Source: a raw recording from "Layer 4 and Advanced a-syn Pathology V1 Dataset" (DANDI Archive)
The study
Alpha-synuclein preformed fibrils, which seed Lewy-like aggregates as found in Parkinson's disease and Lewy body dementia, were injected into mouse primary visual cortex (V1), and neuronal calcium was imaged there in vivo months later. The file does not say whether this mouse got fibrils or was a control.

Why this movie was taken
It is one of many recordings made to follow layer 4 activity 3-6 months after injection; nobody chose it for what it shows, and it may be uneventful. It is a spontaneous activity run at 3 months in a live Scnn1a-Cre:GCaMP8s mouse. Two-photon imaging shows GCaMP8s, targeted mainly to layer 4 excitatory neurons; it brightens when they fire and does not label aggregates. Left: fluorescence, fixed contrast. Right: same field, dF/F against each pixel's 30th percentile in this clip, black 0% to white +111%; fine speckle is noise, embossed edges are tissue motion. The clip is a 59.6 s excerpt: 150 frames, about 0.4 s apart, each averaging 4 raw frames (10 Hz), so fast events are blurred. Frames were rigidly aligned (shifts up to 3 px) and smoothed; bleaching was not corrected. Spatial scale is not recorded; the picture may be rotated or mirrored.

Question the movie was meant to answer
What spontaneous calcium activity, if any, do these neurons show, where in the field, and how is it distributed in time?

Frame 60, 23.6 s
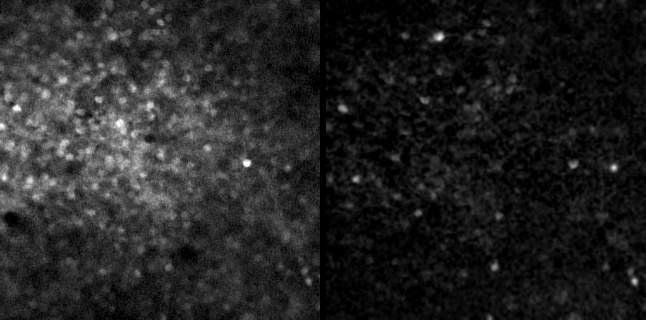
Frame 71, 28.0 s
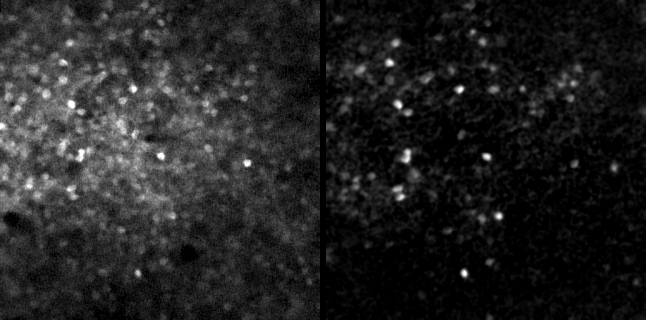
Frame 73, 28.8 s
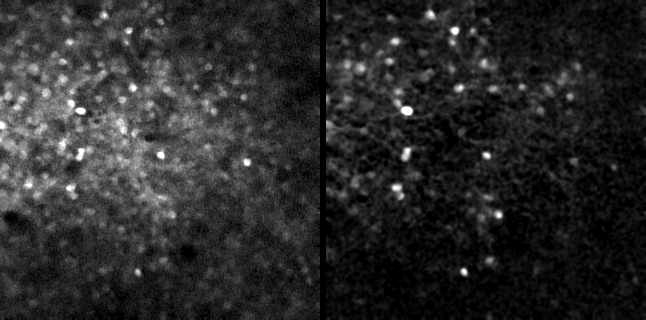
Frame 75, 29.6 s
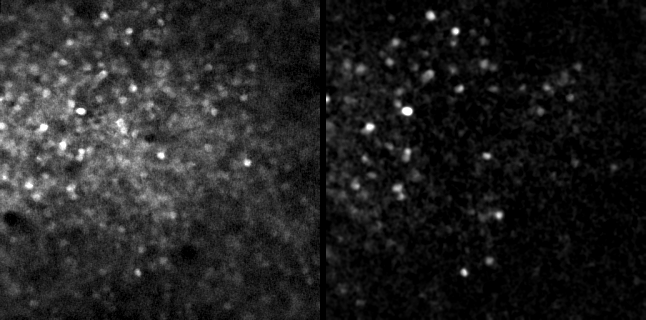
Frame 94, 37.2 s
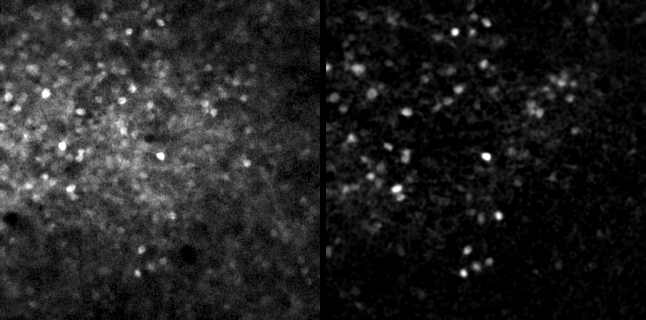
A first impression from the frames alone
The brightest pair dims markedly for much of the middle of the clip, against my summary's claim that it stays bright. The pair is prominent up to 18.4 s and again from about 43 s. At 25.2, 27.2 and 34.0 s it barely stands out, with partial returns near 30.4 and 38.8 s. In that interval a different roster leads: the strongest responder, the pair inside the dense region and the lower-edge pair. Inference: the clip may contain two slow states, an early-and-late one and a middle one. If the cause is axial drift, much apparent turnover is a change of plane. If the pair really went quiet, its brightness is partly activity rather than only strong expression. Either reading changes my earlier interpretation.

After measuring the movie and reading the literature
Two brightest touching neurons dim and recover separately
The two brightest touching neurons in this patch of mouse visual cortex fade for many seconds in mid-clip and brighten again about eleven seconds apart, most simply because their activity falls and returns, although a small change of focal depth near 24 s may contribute.

The brightest objects in this layer 4 field are two touching somata. The first reader saw them fade in mid-clip, and both do. The upper cell falls from about 370 to 295 units and the lower from about 345 to about 255 at its lowest, while the mean surround stays within 163-187. Both clip the display when bright, so the real fall is larger. Both recover, so bleaching is not the cause. Averaging four frames and rigid alignment cannot create a dip of 10-25 s; clipping hides its size, and a one-minute excerpt can make ordinary slow fluctuation look like states.

They do not behave as one unit. The lower cell recovers at 38 s, the upper at 49.2 s; at 43 s only the lower was back. They are not fully independent either: their slow correlation is 0.42-0.53.

Was this activity or a change of plane? Depth was not measured, because there is no z-stack. Activity is the better explanation. In two of three sudden rises the upper cell brightens without its touching neighbour; the third, at 12.4 s, is shared and does not count. At two times when the upper cell is equally bright, the lower differs by about 100 units. Cells low in the middle fade at a median of 20.4 s, whereas cells high in the middle rise at 25.0 s, which one jump of plane would not give. Two of three vessels keep their outline.

Important evidence goes the other way. Texture far from any detected soma changes more at 24.0 s than at any other time, just as the upper cell drops sharply and 36 of 64 middle-high cells start to rise (24-28 s). Texture between cells carries the middle state, and one vessel's edge moves up to about a pixel on one side. The texture change is strongest near somata, which suits halos and dendrites, but a small axial shift near 24 s remains possible.

The wider middle roster exceeds a shifted-cell null even after searching over windows and dropping clipped cells, but the counts only just exceed chance: 64 of 271 higher, 49 of 271 lower. Late activity barely resembles early activity (0.02), and one of five other movies shows the arrangement, marginally. Large slow dips of bright cells appear in all five.

No source paper was found; the record is silent. Transient spontaneous ensembles in V1 are known (PMC8376248). Injection status is unknown, so nothing here bears on synuclein. The useful result is a correction: the pair is two cells with partly separate dimming, and its prominence is probably partly activity.

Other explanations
1. Axial drift as main cause, about 15%. Evidence as listed against the best explanation, chiefly the 24 s texture change. Against: two clean A-only steps, staggered timing, two stable vessels. Cell turnover needs six components for 81% of variance against two for 96% in a simulated depth coordinate, but this rejects drift only as the sole cause, since real activity on top of drift is also many-dimensional. Low-variance texture looked stable (early-middle 0.984; injecting 5% foreign texture gave 0.974), but that mask was chosen for stability and is biased.
2. Two discrete global states, about 9%. For: the statistic survives clipping removal and window search. Against: late barely resembles early (0.02); onsets are spread over seconds; 1 of 5 other movies, marginally. Drift could also produce the statistic.
3. Lateral motion, bleaching or processing, about 1%. Small residual shifts, recovery, near-flat annulus.
4. Synuclein-related activity: untestable; injection status unknown.

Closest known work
Nearest: PMC8376248 (opened, passages). Same: coactive groups in spontaneous V1 two-photon activity, stable and transient, tested with circular shifts. Differs: layer 2/3, GCaMP6, sessions to weeks. What is left as new: only the description of these two cells in one minute; no new mechanism.
PMC8643497 (opened, passages): striatal fibril injection raises spontaneous activity and synchrony in S1 layer 2/3. Same: fibril model, two-photon. Differs: region, layer, 9 months, has controls.
PMC7318612 (opened, passages): axial motion of several micrometres alters fluorescence; states that somata change relatively little for a few micrometres. Same: the drift issue. Differs: synapses, dye-filled vessels, reference stack.
PMC10060165 (opened, passages): jGCaMP8s half-decay about 0.2 s in a fly visual assay. That 10-25 s changes are not single-spike kinetics is inference.
PMC11452489 (abstract only): plateau depolarisations in cultured neurons; a lead only.

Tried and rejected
- Depth matching to other sessions: fields do not match.
- 12.4 s step as proof of independence: dropped, B, C and the annulus also rose.
- Fixed-threshold vessel area: follows field brightness (steps at about 6, 18, 55 s); replaced by half-contrast edges. Its correlations with A are reported.
- Low-variance texture: biased; repeated on all non-soma and far pixels, where middle and 24 s changes appeared.
- Texture components against cell components: correlate 0.91-0.96 for the first three, so they cannot separate drift from halo or dendrite signal.
- Dark-void pixels: middle 0.758 vs early-late 0.862, not independent of activity.
- Ranking A's step against the field: at each step 18-30 smoothed pixel positions rose as much, so the jump is not unique to A.
- A check returned nothing and was rerun as a check.

